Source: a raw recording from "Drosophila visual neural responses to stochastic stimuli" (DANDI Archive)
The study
The authors image neurons of the motion-detection circuit in the optic lobe of living fruit flies by two-photon microscopy during visual stimulation. They alter ion channel expression in single cell types and ask how the timing of inputs to the direction-selective T4 and T5 cells relates to speed tuning.

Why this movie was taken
It is one of many recordings collected to measure response dynamics of individual cell types. This is a female control fly (Tm3_ArcLD, no manipulation listed); other flies carry RNAi against the potassium channel slowpoke in Tm3. Tm3 neurons, excitatory medulla inputs to T4, carry the voltage indicator ArcLight, which dims slightly on depolarisation. One grey panel shows fluorescence, excited at 930 nm. The clip is a late excerpt (raw frames 8821-9600 of 10060), 4 raw frames averaged per frame, about 0.31 s apart, 0 to 59.69 s. Times assume 13 Hz; a header says 3 Hz, taken to be an error. Stimulus content and times, and the scale, are not stored. Frames appear already motion-corrected, which can leave black margins and jumps; smoothing is 1 px, contrast fixed, bleaching uncorrected. Stripes or uniform flicker are probably stray stimulus light. Averaging hides fast changes, and voltage signals may be too small to see.

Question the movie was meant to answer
How does the fluorescence of control Tm3 neurons vary over time during a visual stimulation session, if visibly at all?

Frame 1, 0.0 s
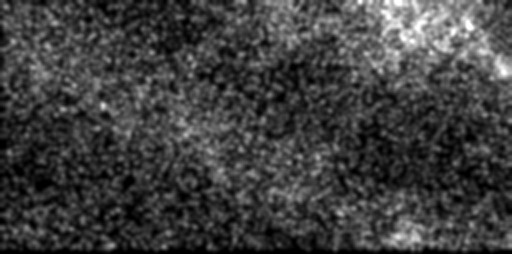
Tm3 neurons carry brightness increments from the outer medulla to the dendrites of T4. In other work, each columnar Tm3 collects input in the outer layers, largely from L1, whose glutamate release falls when light rises; Tm3 therefore depolarises to ON steps and releases acetylcholine onto T4 in layer M10, with further terminals in the lobula. T4 compares such inputs with differently timed ones from neighbouring columns, so the kinetics of Tm3 voltage help set which speeds T4 prefers. Slowpoke, a calcium-activated potassium channel, can speed repolarisation, and this control fly provides the reference for its knockdown. ArcLight sits in the membrane and dims as Tm3 depolarises, so an ON response should appear as a small, transient loss of fluorescence.

At this late point in the session, Tm3 membrane still carries detectable indicator: one densely labelled patch glows in a corner of the field, a fainter diagonal band crosses the middle, and darker neuropil lies between. The patch and band are probably arbors in different layers, but no single cell or column can be resolved, and the layers cannot be named. Brightness here reflects indicator and membrane density as much as voltage, so one frame cannot show whether Tm3 is resting or responding.

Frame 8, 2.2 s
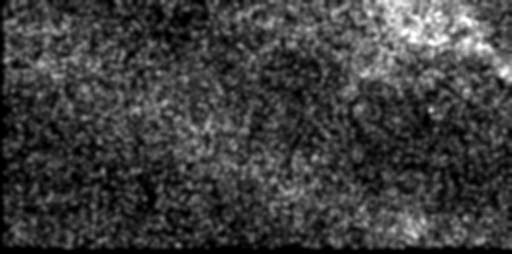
Tm3 neurons show no voltage response that can be picked out over these two seconds. The dense arbor patch, the diagonal band and a smaller bright cluster near the band's lower end all keep their places and their relative brightness, while the grain within them reshuffles from frame to frame without building into a sustained dimming. That persistence supports reading them as real labelled neuropil rather than noise, and it argues against a large depolarisation shared by the whole Tm3 population.

It does not show that the cells are silent. In other work, ArcLight signals in medulla neurons amount to a few percent and their transients last a fraction of a second, so 0.3 s averages would blunt them. Neighbouring columns may also see light and dark at different moments, so their opposite voltage changes would probably cancel within an unresolved patch. The slight sharpening and softening of the dense patch is no larger than this flicker.

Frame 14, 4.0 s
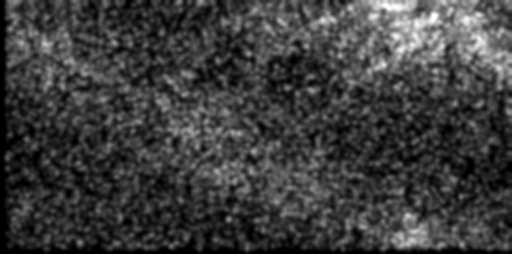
Tm3 again gives no separable voltage response: the dense arbor patch, the diagonal band and the small cluster near its lower end all persist without a lasting dimming or recovery.

The one feature that varies is the patch's outer margin, where labelled membrane forms a narrow, beaded edge at 2.2, 2.8 and 3.7 s but looks more diffuse at 2.5, 3.4 and 4.0 s. A depolarisation should lower ArcLight fluorescence while leaving the arbor's outline in place. Here the edge blurs and returns within one or two frames, which fits slight brain movement through the focal plane, or photon noise, better than a change in membrane potential. In live flies, muscle contractions and haemolymph pumping commonly shift the brain by about a micrometre. The edge may be a row of Tm3 processes or terminals bordering a layer, but this is a guess.

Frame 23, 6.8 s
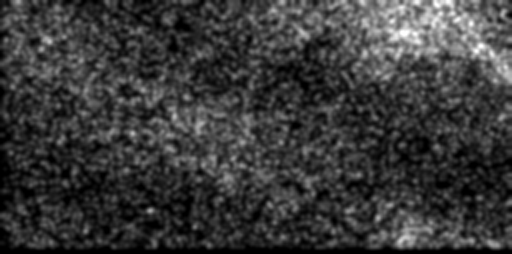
Tm3 membrane potential again produces no fluorescence change that stands apart from noise: the dense patch, the diagonal band and the small cluster keep their places and rank of brightness through 6.8 s.

The strongest fluctuation is a bright clump at one end of the patch's outer edge, clear at 4.3 and 5.5 s, weak at 5.8 s and a smooth streak by 6.8 s. Dimming there would have the right sign for depolarisation, but the clump partly returns at 6.2 s. The strip left by motion correction beside the field also narrows after 4.0 s, so some brain movement was being corrected, which supports the earlier reading of the edge.

Such a record is compatible with working cells. If the stimulus was stochastic, as the dataset title suggests, each Tm3 would probably follow local light with brief, graded voltage swings around its mean. Those would be recovered by aligning many responses to the stimulus, not by watching single trials.

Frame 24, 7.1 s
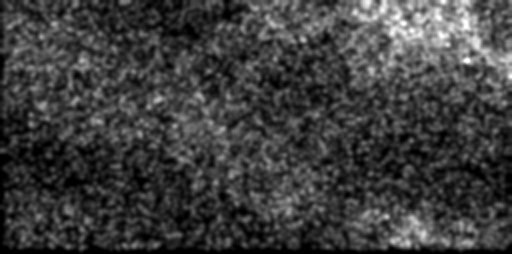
Tm3 neurons still show no resolvable voltage response. The smooth streak that replaced the bright clump at the patch's outer edge at 6.8 s has broken back into separate bright spots by 7.1 s, so the weakening there did not last and gives no evidence of depolarisation. Within the diagonal band, the fine grain rearranges completely in 0.3 s while the band itself stays put. Arbors do not remodel that fast, and a voltage change would scale the brightness of fixed membrane rather than redraw it, so the grain is mainly photon noise, perhaps with slight movement.

The small cluster near the band's lower end looks slightly brighter. With ArcLight that would be the sign of hyperpolarisation, as expected in an ON cell when its local light falls, but one step of this size is within the flicker.

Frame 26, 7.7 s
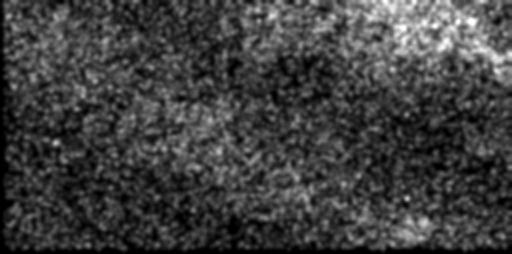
Tm3 neurons still show no lasting voltage change. The small cluster near the band's lower end, slightly brighter at 7.1 s, has faded again by 7.7 s, so that rise gives no evidence of hyperpolarisation. The part of the diagonal band farthest from this cluster looks weaker at 7.4 s, by about 8%, and at 7.7 s is brighter than its local average. Loss and return of ArcLight fluorescence is the pattern expected of a brief ON depolarisation, but here it rests on one frame, the patch flickers the same way, and the grain is redrawn rather than uniformly dimmed, so noise and field-wide flicker explain it at least as well.

The patch's outer edge has changed from separate spots back into a continuous streak, and this repeated alternation suggests that the same labelled membrane is being sampled unevenly. If Tm3 is following local light, its signal remains below what single frames can separate.

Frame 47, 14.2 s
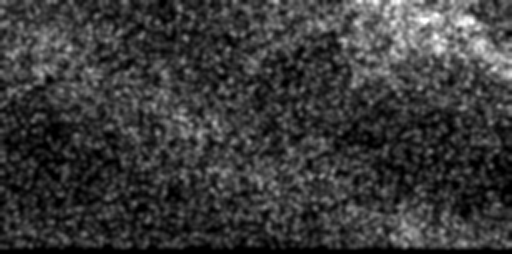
Tm3 fluorescence is steady until about 12 s and then begins to fall everywhere at once. By 13-14 s the dense patch and the diagonal band are each about 6-7% below their level over the first 11 s, the small cluster is about 10% below, and the darker neuropil has lost a similar fraction, while all three arbors keep their places. Dimming is the ArcLight sign for depolarisation, and a loss shared by all arbors is what a population-wide depolarisation would give.

The evidence for that is weak, however. The loss builds over seconds, and the faintest neuropil dims in proportion with the densest arbor, as if the whole image had been scaled. A slow focus drift or a change in excitation or light collection would do this too. The dark neuropil probably carries some out-of-focus Tm3 light, so its dimming does not exclude the cells. Bleaching alone is unlikely to begin so suddenly after twelve steady seconds.

A short streak in the band at 9.8 s does not persist, so it cannot be called a neurite or a response.

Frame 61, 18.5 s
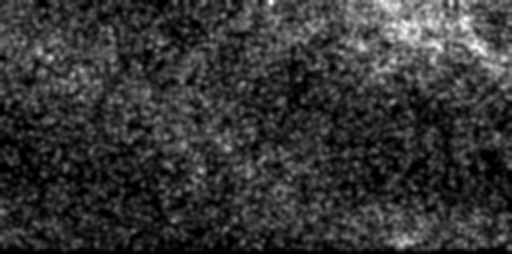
Tm3 fluorescence continues to fall, and by 16.5-18.5 s the dense patch and the diagonal band are about 15% below their level over the first 11 s, the small cluster about 20% below. Most of the loss took about five seconds, centred near 14 s.

A real depolarisation of this size would be remarkable. ArcLight in cultured cells loses 30-40% of its fluorescence for a 100 mV depolarisation (PMC4242678), so 15% would ask for several tens of millivolts held across all labelled arbors, far more than the graded signals expected of medulla neurons. The dark neuropil has dimmed by about the same fraction as the patch, so a slow change in focus, excitation or light collection is likelier. A fall in intracellular pH is a remote alternative, because ArcLight's fluorescent protein is pH sensitive.

The patch's outer edge is broad at 14.2 s, carries isolated bright spots at 16.3 and 16.9 s and narrows to a thin streak by 18.5 s. Voltage should scale the brightness of this membrane without changing its width, and photon noise on a fixed beaded edge is enough to give these changes. Small graded swings could still be driving transmitter release without showing here.

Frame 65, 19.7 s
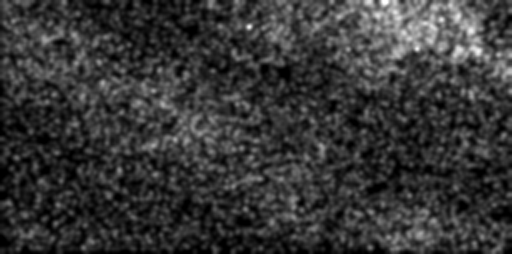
Tm3 fluorescence stays low over this further 1.2 s: the patch and band remain about 15% below their early level and the small cluster about 25% below. A single dimmer frame at 18.8 s affects the band and the dark neuropil but not the patch, so it is flicker rather than a Tm3 response.

The patch's outer edge goes from a thin streak at 18.5 s to separate spots, with one bright bead at 19.1 and 19.4 s that gives way to a pair of spots by 19.7 s. Depolarisation would dim this membrane without redrawing it. Photon noise alone can produce such changes, although the margin strips left by motion correction also shift around 19.1 s.

On the patch's side toward the band's upper end, a short bright streak appears at 19.1 s and, less distinctly, at 19.4 s, but is lost by 19.7 s. When the frames so far are averaged, a fine oblique process lies along this course, clearly brighter than the tissue on either side. The streak is therefore probably part of a real Tm3 neurite, perhaps an axon running between the band and the brighter region, that noise usually hides in single frames. Its fading is too little evidence of depolarisation.

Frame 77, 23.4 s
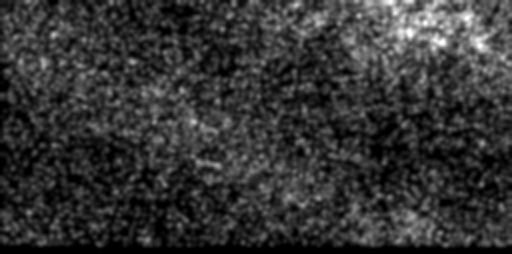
Tm3 fluorescence holds at its lower level over these nearly four seconds, with the patch and band about 13-15% below the first 11 s and the small cluster about 24% below. Nothing recovers yet and nothing falls clearly further. ArcLight itself responds in tens of milliseconds in other work, so a brief light response would not hold it down for this long. A sustained change in imaging conditions remains the likelier cause.

The patch's outer edge is a compact clump at 20.3 s, contains a single bright bead at 21.5 s and breaks into several separate spots by 22.2 and 23.4 s. Depolarisation would dim this membrane as a unit, whereas here bright points are redrawn while their surroundings stay much the same. Photon noise over fixed beads of labelled arbor is enough to explain it. The motion-correction strip along the field's lower margin widens over the interval, so slight movement may add to it.

A short bright streak within the band at 23.4 s could be a Tm3 process, but one frame cannot separate it from noise. Any graded responses to local light are still hidden below this flicker.

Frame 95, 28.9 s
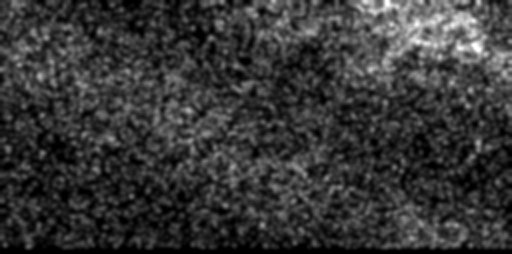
Tm3 fluorescence stays low for another five and a half seconds. The patch, band and dark neuropil remain about 14% below their early level, and the small cluster, about 25% below, has lost more than the rest. That difference could mean that the cluster's membrane is more depolarised, but it could equally mean that this small arbor lies where a slight drift in focus costs more light. Nothing here tells the two apart.

The clump at the patch's outer edge is compact at 25.2 s, weaker at 27.1 s and bright again at 28.0 and 28.9 s. Its return to about the same place suggests a real, densely labelled piece of Tm3 arbor. The patch's inner margin also forms a similar arch around darker neuropil at 25.2 and 28.9 s but is less defined between them. Depolarisation would dim this membrane without blurring its outline, and photon noise over a fixed margin, with slight movement, can account for the change.

The short streak in the band at 23.4 s is gone by 24.3 s, which weakens its reading as a Tm3 process. Isolated bright points at 27.1 and 28.0 s lie in different places and do not persist, so they are probably detector noise rather than neural signals.

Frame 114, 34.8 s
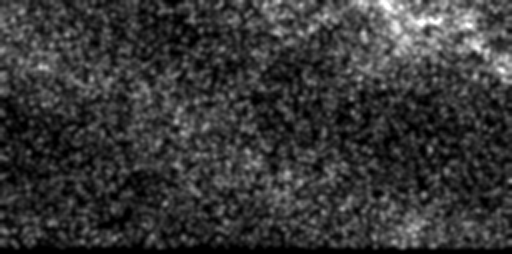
Tm3 fluorescence has begun to creep back. The patch and band now average about 11-13% below their level over the first 11 s, against about 14% in the preceding interval, and the dark neuropil rises with them. The small cluster has barely changed. A recovery that starts so slowly and includes the faintest neuropil shows that the earlier loss was not simply bleaching, and it still looks more like a slow change in focus or light than Tm3 repolarising.

The clump at the patch's outer edge reappears in nearly the same place at 30.8, 32.0 and 34.8 s, which strengthens its reading as a real piece of labelled Tm3 arbor. The patch as a whole looks diffuse at 33.8 s, but by 34.8 s its outer edge is a sharper, beaded line, with another bright clump farther along the edge. Brightening is the ArcLight sign for hyperpolarisation, as an ON cell would show when its local light falls. Here, though, the patch's overall brightness does not rise with the edge and only one frame shows it, so noise over a fixed edge explains it.

The small cluster looks ring-like at 28.9 s and more compact from 32.0 s. Arbors are unlikely to remodel on this scale in seconds, so this too is probably noise.

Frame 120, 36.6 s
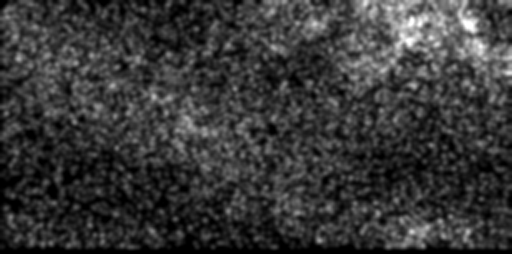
Tm3 neurons show no new voltage response in these two seconds. The dense patch, the diagonal band and the small cluster all persist to 36.6 s at roughly the reduced level of the preceding seconds, with the patch and band about 12-13% below their early brightness. The sharp, beaded outer edge of 34.8 s is diffuse by 35.1 s, so its brightening gives no evidence of hyperpolarisation.

At both 35.4 and 36.6 s, a bright spot lies beside the patch toward the band's upper end and a brighter zone sits midway along the band. The spot lies on the fine oblique process beside the patch, so it is probably a piece of real Tm3 neurite. Its pairing with the band is no evidence of a shared event, because across the frames so far the two brighten independently. A shared hyperpolarisation should have brightened the intervening arbor too, and it did not.

The small cluster is briefly ring-like at 35.1 s and compact by 35.4 s, which supports noise rather than remodelling.

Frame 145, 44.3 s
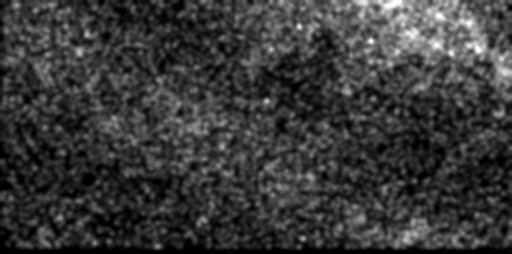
Tm3 fluorescence recovers a little further over these nearly eight seconds. The patch, the band and the field as a whole are now about 9% below their level over the first 11 s, and the small cluster about 20% below. The rise is gradual and the arbors keep their places, so it shows no onset that could be tied to a stimulus and is probably the slow return of focus or light rather than a repolarisation.

The clearest brief change is at 41.8 s, when the patch's inner margin sharpens into a thin arch, a clump brightens on its outer edge and the spot on the fine process beside the patch, toward the band's upper end, returns. By 43.1 s the arch and clump have softened. Hyperpolarisation would brighten ArcLight but would not thin the margin into a line. Process and margin tend to sharpen together slightly more often than chance would give, which suggests that small residual movement adds to the photon noise.

The isolated bright points at 44.3 s are probably detector noise.

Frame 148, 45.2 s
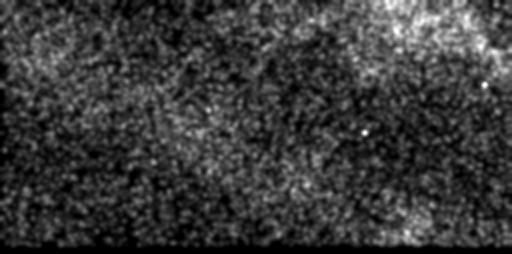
Tm3 neurons show no separable voltage response over this further second: the dense patch, the diagonal band and the small cluster near its lower end all persist to 45.2 s, and none dims and then recovers as a whole.

The patch's outer edge gathers into two bright beads at 44.9 s, then returns to a more continuous, beaded streak by 45.2 s. Hyperpolarisation would brighten ArcLight along this membrane without concentrating the signal into beads, so uneven sampling of the same Tm3 arbor, through noise or slight movement, remains likelier.

The isolated bright points of 44.3 s are gone by 44.6 s, which supports reading them as detector noise. New ones appear at 44.9 s in the band and at 45.2 s in the darker neuropil, each in a single frame and a different place. A labelled process or a graded Tm3 response would be expected to stay tied to one piece of membrane, so these points say nothing about activity.

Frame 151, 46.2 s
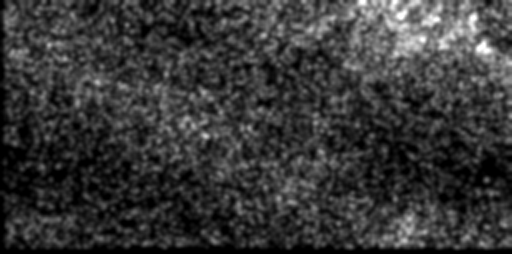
Tm3 neurons again show no separable voltage response: the dense patch, the diagonal band and the small cluster near its lower end all persist to 46.2 s, and none dims and then recovers as a whole.

The clump at the patch's outer edge is present at 45.5, 45.8 and 46.2 s, compact, then drawn out, then compact and brightest. Its persistence over three frames adds to the evidence that it is a dense piece of labelled Tm3 arbor. Local hyperpolarisation would brighten it, but would not reshape it, so noise or slight movement remains likelier.

At 45.8 s a short streak beside the patch, toward the band's upper end, appears together with bright spots on the patch's inner margin. The streak lies on the fine oblique process and is probably a stretch of real Tm3 neurite that noise has briefly left visible. The pairing is not evidence of a shared event, because neither feature is unusually bright in this frame. The isolated points of 45.2 s are gone by 45.5 s, as expected of detector noise.

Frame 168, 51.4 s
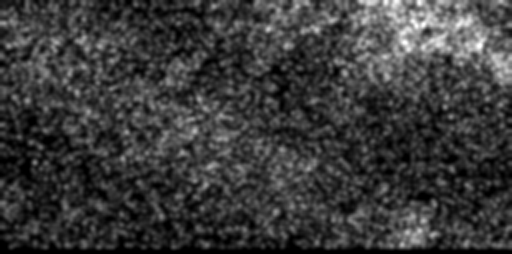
Tm3 fluorescence continues its slow recovery. The patch and band average about 8% below their level over the first 11 s in these five seconds, and the small cluster about 15% below, with no separate brief response standing out.

The small cluster looks faint from 47.1 to 48.6 s and brighter again by 50.5 and 51.4 s. Loss and return of ArcLight fluorescence could mean a local depolarisation lasting a second or two, but relative to the field the difference is only about 6%, the cluster flickers by about 7% from frame to frame, and at 47.4 s it is back near its average. It cannot be called a response.

The compact clump at the patch's outer edge is drawn out by 47.1 s, merges into a continuous streak at 48.6 s and is a bead again at 49.5 s, as noise over a fixed beaded edge would give. Motion correction also shifts repeatedly, so slight movement may add to it. At 51.4 s a short streak beside the patch, toward the band's upper end, lies along the fine oblique process, which supports its reading as a Tm3 neurite.

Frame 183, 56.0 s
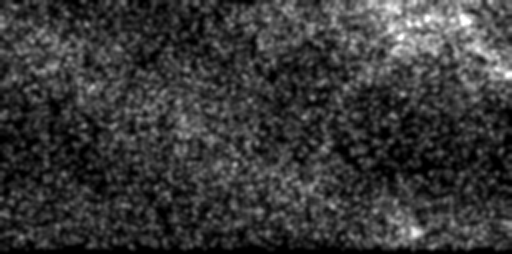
Tm3 fluorescence is now about 5% below its early level in the patch and band and about 11% below in the small cluster, so most of the earlier loss has been regained over these tens of seconds. No arbor shows a separable brief response in this interval.

The patch's outer edge is a thin, straight line at 52.3 s, broader and curved at 52.9 s, and a short line again at 53.5 s. A motion-correction strip appears at the side margin at 52.9 s but not in the two frames with the line, so slight movement may have contributed, although noise alone can redraw this edge. The line's return makes a labelled Tm3 process or layer border plausible. Hyperpolarisation would brighten the membrane without thinning it.

Bright points midway along the band at 54.5 s are lost by 55.4 s. The small cluster gains a bright bead at 56.0 s, but one frame cannot distinguish local hyperpolarisation from noise.

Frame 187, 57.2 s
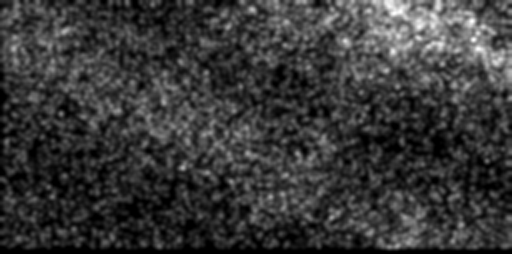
Tm3 neurons show no separable voltage response over this further second: the dense patch, the diagonal band and the small cluster near its lower end all persist to 57.2 s, and none dims and then recovers as a whole. The bead in the cluster at 56.0 s is already gone at 56.3 s, so it gives no evidence of hyperpolarisation. The cluster then looks ring-like, compact and finally diffuse, too fast for remodelling and more like uneven sampling of the same membrane.

A bright bead on the patch's outer edge holds nearly the same place at 56.6 and 56.9 s, as expected of a dense piece of labelled arbor. By 57.2 s it has given way to smaller spots and a thin line. Depolarisation would dim it, but would not redraw the edge, so noise or slight movement remains likelier. Short streaks at the patch's inner margin (56.6 s) and in the band (56.9 s) each last one frame and cannot be called neurites.

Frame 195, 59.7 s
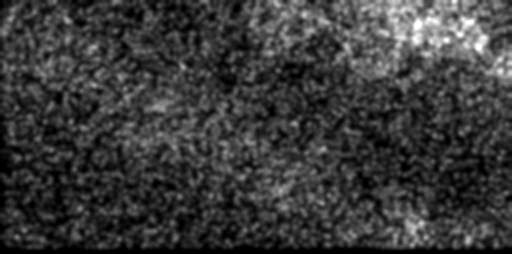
Tm3 fluorescence ends the clip steady but incompletely recovered, with the patch and band about 6-8% below their level over the first 11 s and the small cluster about 12% below. A bead on the patch's outer edge holds nearly the same place at 58.8, 59.4 and 59.7 s, as expected of a dense piece of labelled arbor. At 59.7 s the patch looks brighter and its inner margin forms an arch around darker neuropil, but the patch as a whole is only about 3% above its local average, within its flicker, so this is no evidence of hyperpolarisation. A lone bright point near the band at 57.5 s does not recur.

Over the minute, these control Tm3 arbors show one lasting change: a shared loss of about 15% between roughly 12 and 18 s, followed by a slow return. It scales bright arbors and dark neuropil nearly alike, so it probably reflects focus or light rather than voltage, although no second channel proves this. Any graded responses to local light remain hidden, and would probably emerge only by averaging fixed regions over many stimulus-aligned trials.

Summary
Tm3 neurons carry brightness increments to T4. In other work, light reduces glutamate release from L1, Tm3 depolarises and releases acetylcholine onto T4, and the time course of its voltage helps set which speeds T4 prefers. ArcLight in the Tm3 membrane should dim slightly during each depolarisation.

Here the labelled membrane forms a dense patch, a fainter diagonal band and a small cluster near the band's lower end, with darker neuropil between. Averaging the frames also shows fine oblique processes beside the patch, and fixed beads on its outer edge. These are probably arbors and neurites at different levels, but no cell, column or layer can be identified. All of them keep their places from 0.0 to 59.7 s. Their fluorescence does not stay constant. It falls by about 15% between roughly 12 and 18 s, stays low to about 28 s, and climbs back to about 6% below its early level by the end. The frame-to-frame redrawing of edges and beads is mostly photon noise, with slight residual movement.

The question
The movie answers partly. Control Tm3 fluorescence varies mainly as one slow, shared fall and partial return. The patch, the band and the darkest neuropil lose nearly the same fraction, while the small cluster and the far end of the patch's edge lose about 25%. The sign fits depolarisation, but ArcLight in cultured cells loses 30-40% per 100 mV (PMC4242678), so a voltage cause would need several tens of millivolts sustained across the arbors. A slow change in focus, excitation or light collection is likelier, and bleaching alone would not recover. None of three other control flies' clips shows a comparable fall and return.

No brief response stands out. In the patch, a shared one-second dip of 8% would have been detected reliably and one of 5% more often than not; in the fainter band even 8% would usually be missed. The cluster's fading at 47.1 to 48.6 s lies within its flicker. The movie does not show that Tm3 was silent: smaller or briefer responses would be lost, opposite responses in neighbouring columns could cancel, and without stimulus times no response dynamics can be measured.

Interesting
First, the field-wide loss and return leaves the layout unchanged but costs some arbors more than others. It could be a slight tilt or drift through focus, or less probably a shift in Tm3 voltage or in intracellular pH, to which ArcLight's fluorescent protein is sensitive. My confidence that it is real is high, but only moderate that it is not voltage. A voltage-insensitive membrane marker in a second channel would separate these.

Second, fixed beads lie on the patch's outer edge and recur throughout the clip. They could be Tm3 terminals or varicosities, or bundles of processes seen end on. I am confident that they are real membrane, but not of what they are. Sparse Tm3 labelling with a presynaptic marker would test this.

Third, a fine oblique process beside the patch persists in every ten-second average, though single frames show it only as an occasional streak. In other work, Tm axons cross the medulla and run through the second optic chiasm to the lobula (PMC6797552), so it could be an axon between layers or one leaving the medulla. I am confident of the process, not of its destination. A z-stack with a neuropil stain would trace it.

